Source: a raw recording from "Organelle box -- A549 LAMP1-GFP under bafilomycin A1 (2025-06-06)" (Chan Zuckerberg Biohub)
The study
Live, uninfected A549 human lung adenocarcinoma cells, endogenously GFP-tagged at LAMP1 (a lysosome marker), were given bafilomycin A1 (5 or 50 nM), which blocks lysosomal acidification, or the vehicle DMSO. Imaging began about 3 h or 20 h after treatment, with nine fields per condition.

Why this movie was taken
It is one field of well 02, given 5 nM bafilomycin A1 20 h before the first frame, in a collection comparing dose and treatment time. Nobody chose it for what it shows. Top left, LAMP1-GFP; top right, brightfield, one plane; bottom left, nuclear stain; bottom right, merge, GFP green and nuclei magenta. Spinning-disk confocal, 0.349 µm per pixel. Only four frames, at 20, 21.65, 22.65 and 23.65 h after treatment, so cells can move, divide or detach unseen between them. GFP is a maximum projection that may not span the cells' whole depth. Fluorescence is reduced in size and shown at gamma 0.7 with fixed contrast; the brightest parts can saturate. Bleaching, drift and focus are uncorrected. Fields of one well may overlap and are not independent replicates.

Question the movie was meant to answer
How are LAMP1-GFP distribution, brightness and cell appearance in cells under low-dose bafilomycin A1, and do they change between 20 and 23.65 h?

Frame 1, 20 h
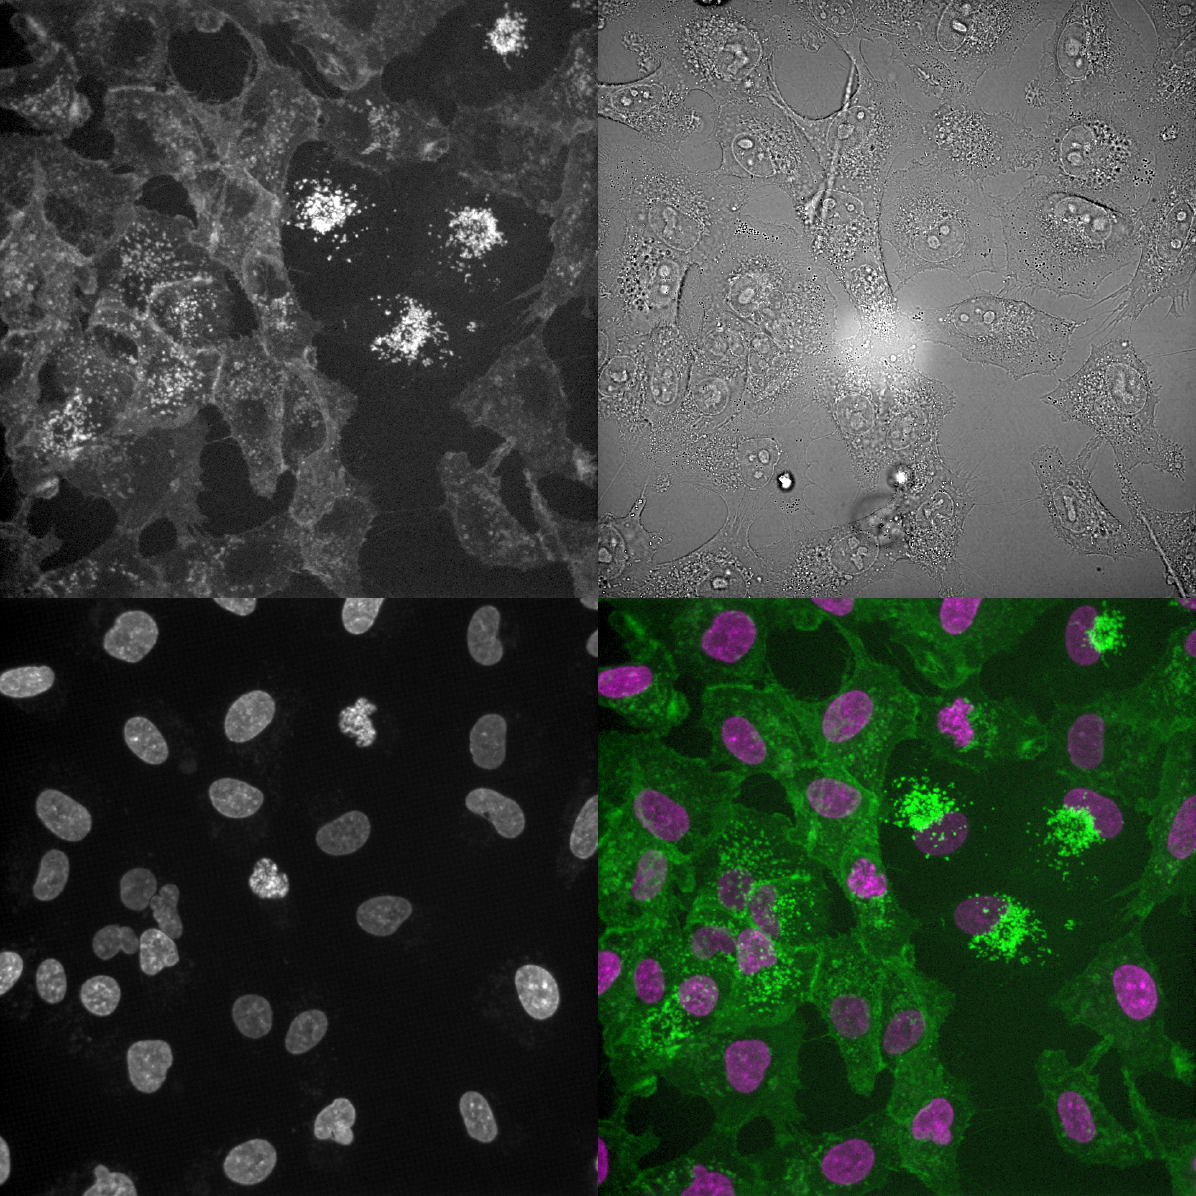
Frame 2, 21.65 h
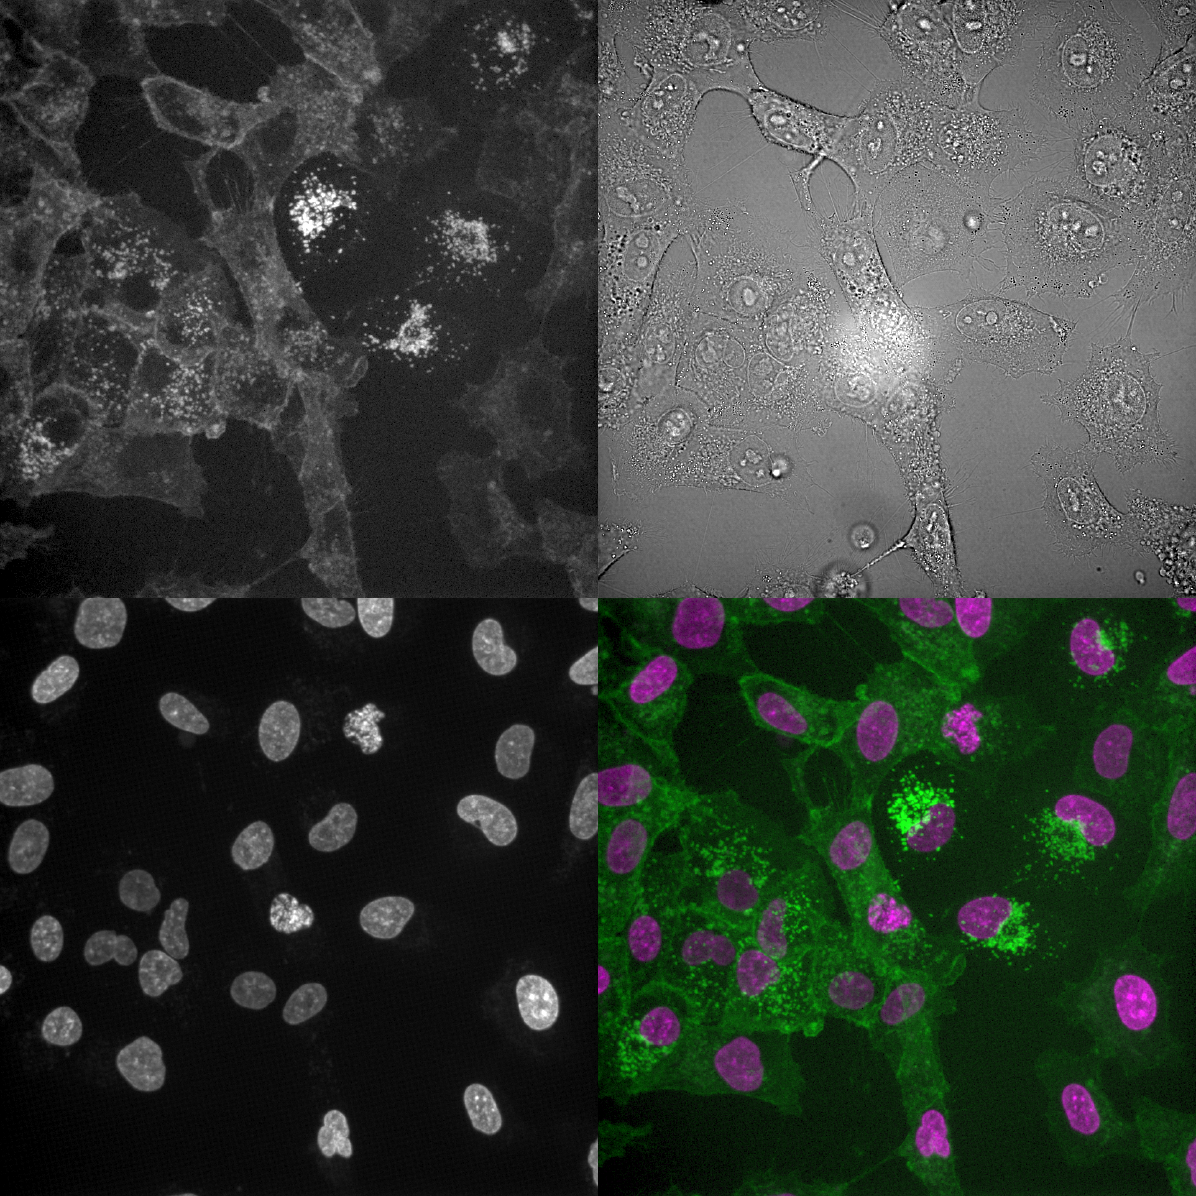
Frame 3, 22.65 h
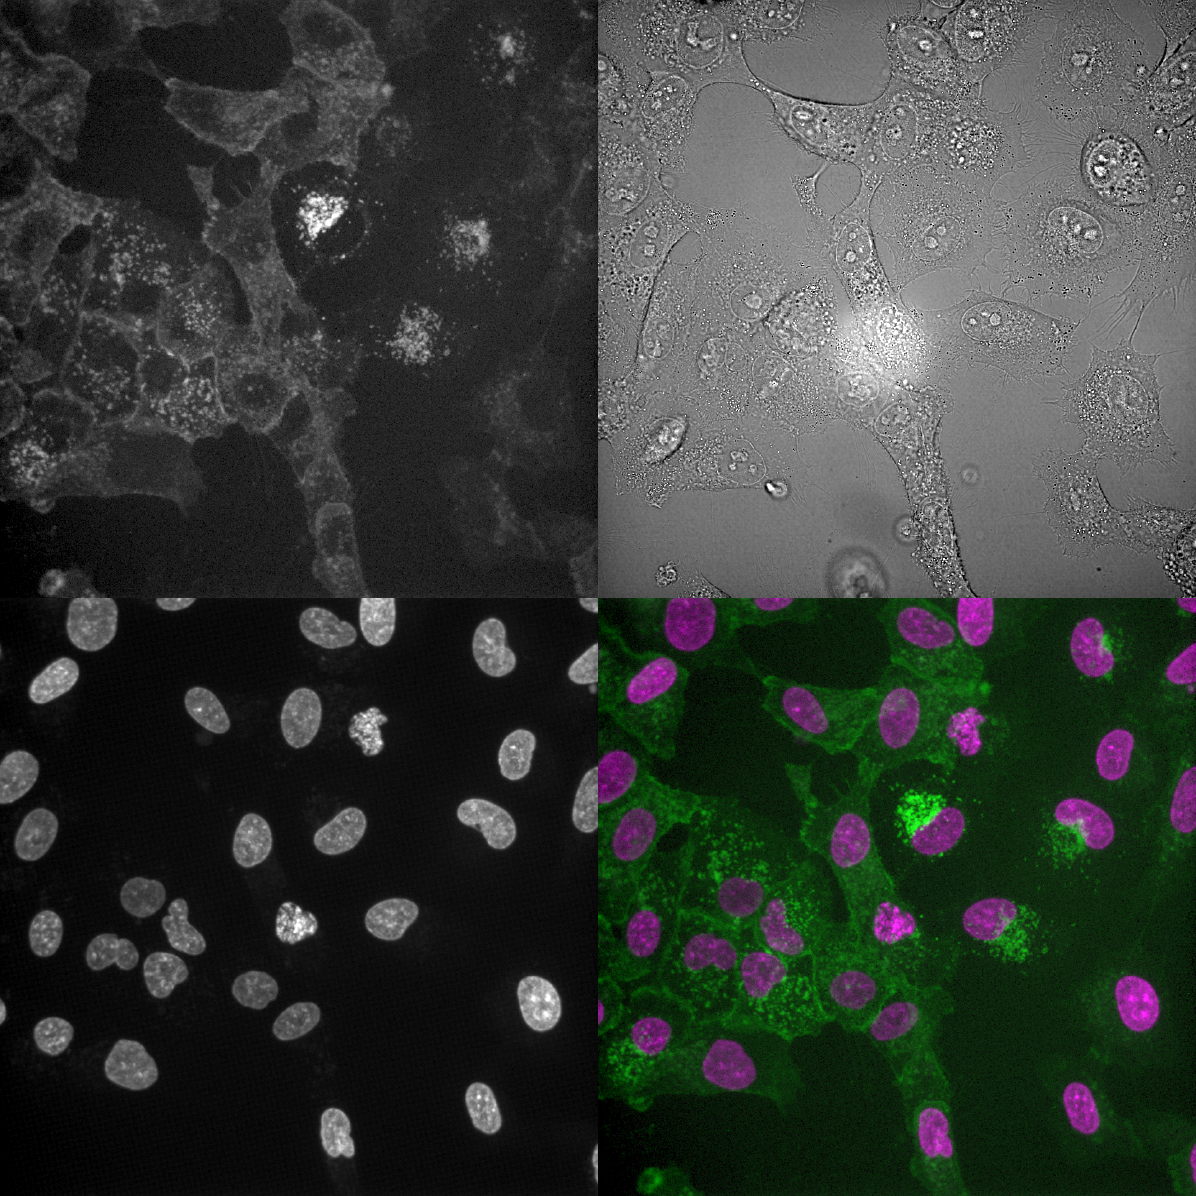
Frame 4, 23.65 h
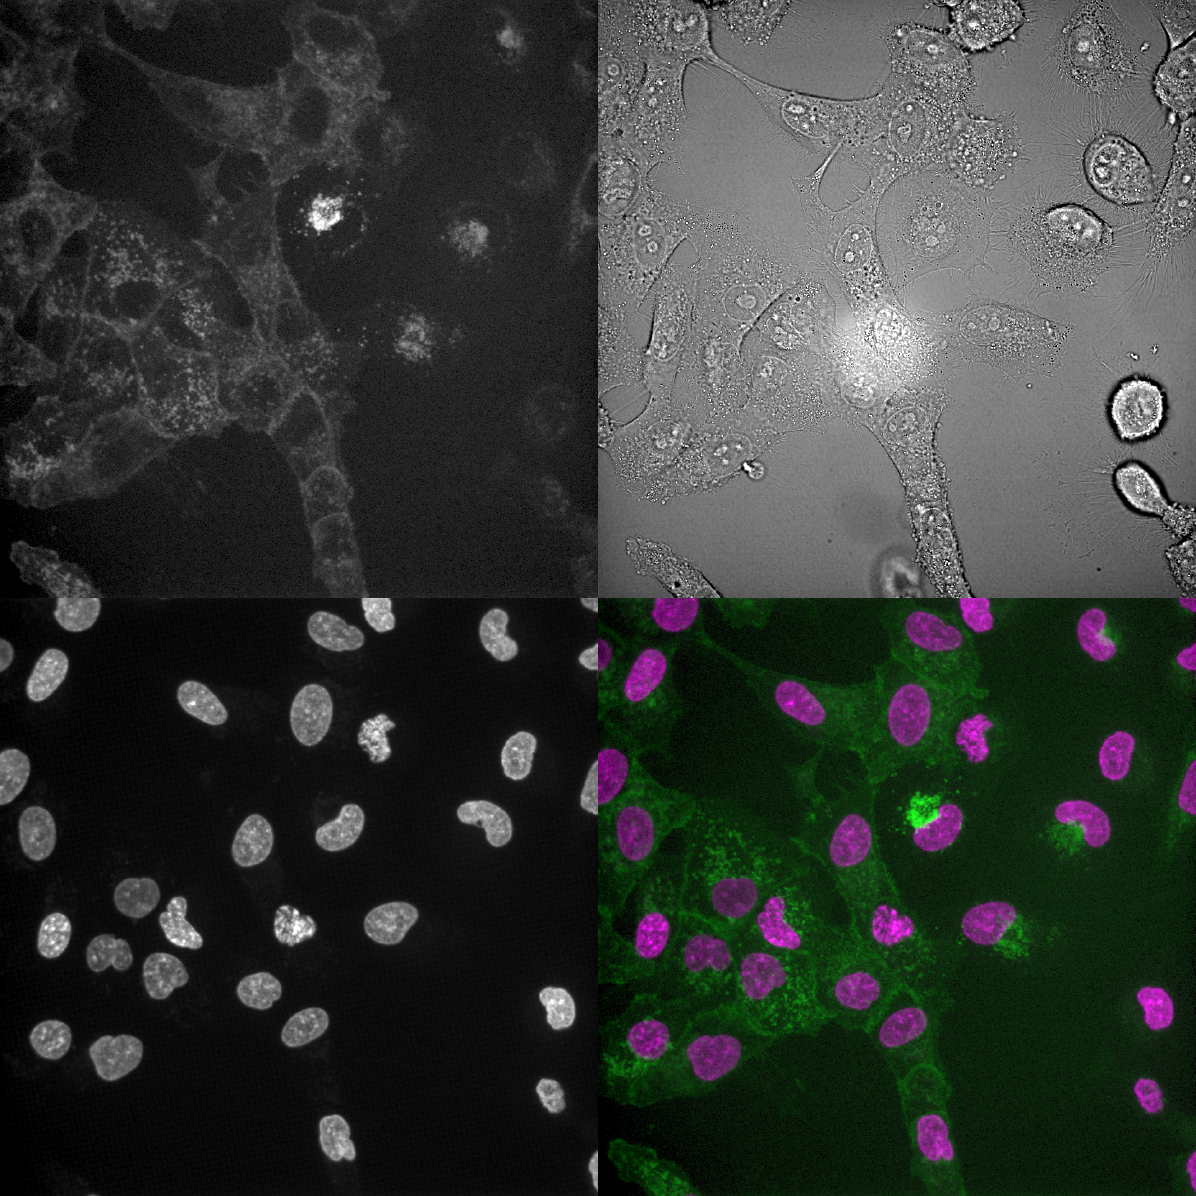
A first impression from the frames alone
Nuclei curve more deeply around compacting lysosome clusters, and the nucleus beside the least compact cluster stays oval. Seen: the nucleus of the cell next to the central strand goes from oval (20 h) to bean (21.65 h) to kidney shape (23.65 h). Its right-hand neighbour goes from notched to crescent, and the upper-right nucleus deepens its notch. Each concavity faces the LAMP1 cluster. The nucleus beside the lower, least compact cluster stays oval. Established: organelles gather at the centrosome by dynein, and centrosomal or actomyosin forces can indent nuclei. Inference: a crowded centrosomal region, pulling on microtubules or cell contraction may bend the nucleus. The graded match across four cells is suggestive, but four cells are few and two of those with curved nuclei also contract.

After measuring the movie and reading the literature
Nuclei dent late beside bright lysosome clusters
In three of four cells with bright lysosome clusters the nucleus became more dented on the side facing the cluster, mostly within the last hour as those three nuclei shrank in outline; all four clusters tightened, so tightening alone did not predict denting, and the cause is untested.

The cause cannot be tested here: the field has four frames, no centrosome, lamin, microtubule or actin marker, and no depth information. What is seen is narrower than first reported.

Four cells carry unusually bright one-sided LAMP1 clouds. In 3 of 4 the nucleus ends with a deeper hollow facing the cloud (C 1.46, R 4.14, UR 2.37 µm), and in 1 of 4 it stays oval (L 0.30 µm). The change is not gradual in any of the three. R and UR were already notched and unchanged until 22.65 h; C dented slightly, recovered, then bent. The main deepening is a single one-hour step.

All four clouds tighten, including the one beside the oval nucleus, and simulated bleaching does not explain it. The oval nucleus does have the least compact cloud at the end, but clouds of nearly equal radius at 20 h go with depths of 0.28, 0.35 and 3.25 µm. So a graded match between compactness and dent depth fails.

In that last step the three denting nuclei lose outline area (12-27%) and the oval one does not. Hull area, which a notch cannot lower, falls too. Fresh retraction fibres are seen around 2 of the 3. Across movies hull loss and depth gain are weakly linked (rho -0.26 outside main, -0.40 in DMSO). Yet only 6 of 27 steps with strong hull shrinkage gained more than 0.3 µm, main's other 18 nuclei show no significant link in the last step (rho -0.17), and 50 nM cells show none. C keeps its footprint by eye, and one shrinking neighbour does not dent. Retraction is therefore my leading but weak inference (about 40%).

A force at the organelle-rich centre stays open (about 25%): large gains occurred in 3 of 4 bright cells and 2 of 18 others, and all five face the LAMP1 side. These tests were chosen after seeing the data. First-frame dents across six movies face LAMP1 only at chance (7 of 18), and LAMP1 brightness predicts neither depth nor gain. Projection or tilt could also produce the dents (about 20%).

No opened movie (0 of 5) contains equivalent bright clusters, so the pattern was not repeated, and drug dependence is unknown. Concave nuclei and late rounding also occur in DMSO. The record has no paper. The nearest opened paper describes kidney-shaped nuclei around a dynein-dependent juxtanuclear body in cytomegalovirus infection (PMC3447744). What remains new is three uninfected cells with a similar geometry changing in about an hour.

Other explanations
1. Cluster compaction or crowding bends the nucleus (about 10%). For: C has strong tightening and a new dent; L is least compact and oval. Against: 4 of 4 clusters tighten but 3 of 4 nuclei dent; equal radii go with depths 0.28-3.25 µm; C's first dent came when its cluster was widest. 
2. Centrosomal microtubule/dynein pull at the bright side, with lysosomes as bystanders, alone or with retraction (about 25%). For: at frame 3 to 4 depth gains >0.4 µm occur in 3 of 4 bright cells and 2 of 18 others (my hand Fisher test, one-sided p about 0.02, but the four cells were picked for this); 5 of 5 of these gains face the LAMP1 side within 37 degrees, and 9 of 13 gains over six movies within 60 degrees (post hoc). Against: first-frame dents over six movies face LAMP1 at chance (7 of 18 within 60 degrees, p=0.62); GFP brightness near the nucleus does not predict depth (rho 0.13, n=117; 0.04, n=111) or gain in main (rho 0.01), and outside main it goes weakly with smaller gain (rho -0.14; DMSO -0.31). Off-centre nuclei bias the angle tests. 
3. Tilt, height or projection change unmasks an existing groove (about 20%). For: retraction changes height; brightfield rims of UR and R look more oval than the stain outline, though the two are offset. Against: C's outline stays sharp and its dent is threshold-stable. 
4. Light damage or cell death with chromatin condensation (about 5% as direct cause; may underlie retraction). Stain brightens in every movie and rounding occurs in DMSO too; not separable here.

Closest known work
Nearest opened: PMC3447744, review of the cytomegalovirus assembly compartment: kidney-shaped nucleus wraps a juxtanuclear membrane body, with lysosomal markers, built on a microtubule organizing centre; dynein is needed for both. Same: hollow faces a juxtanuclear organelle cluster. Differs: infection, enlarged nucleus, lamina remodelled. Left as new: only that 3 uninfected A549 cells under bafilomycin show a similar geometry changing within about an hour. 
PMC2593798 (opened): juxtanuclear huntingtin aggregates distort the lamina; fixed cells, solid aggregates. 
PMC10308086 (opened): excess lamina area folds in rounded or partly spread cells and smooths on spreading; model and other cells, no lysosomes. 
PMC10165398 (opened): interphase cells losing adhesion round by actomyosin and leave retraction fibres; no nuclear dents in passages read. 
PMC12863304 (opened for keywords, no match): abstract describes interphase nuclear aberrations under paclitaxel via SUN2. 
PMC11468280 (not opened; abstract): Hoechst live-imaging light toxicity.

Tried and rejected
Bleaching as the whole reason for cluster tightening: rejected by simulation. Notch geometry as the whole reason for the area correlation: hull area gives nearly the same values. General rule that shrinking nuclei dent: rejected, 21 of 27 hull-shrinking steps gained 0.3 µm or less. LAMP1 brightness or polarity predicting depth: no relation, with a measure that does pick up the dents visible by eye. LAMP1 alignment of first-frame dents: chance. Clumpy multilobed and touching nuclei were excluded from checks population and 36 tests. Fewer nuclei are tracked in the first interval (8 in main), so early progression elsewhere is poorly sampled. Projection: GFP is a maximum projection and depth is lost; the stain's projection is not stated. Tilt or a height change could therefore produce or exaggerate a dent, and a cluster above or below the nucleus would look adjacent. Saturation affects frame-1 radii somewhat. Fixed-contrast display and gamma were undone approximately for measurement; clipped background cannot be recovered. No averaging over time was used; four frames hide the order of events.

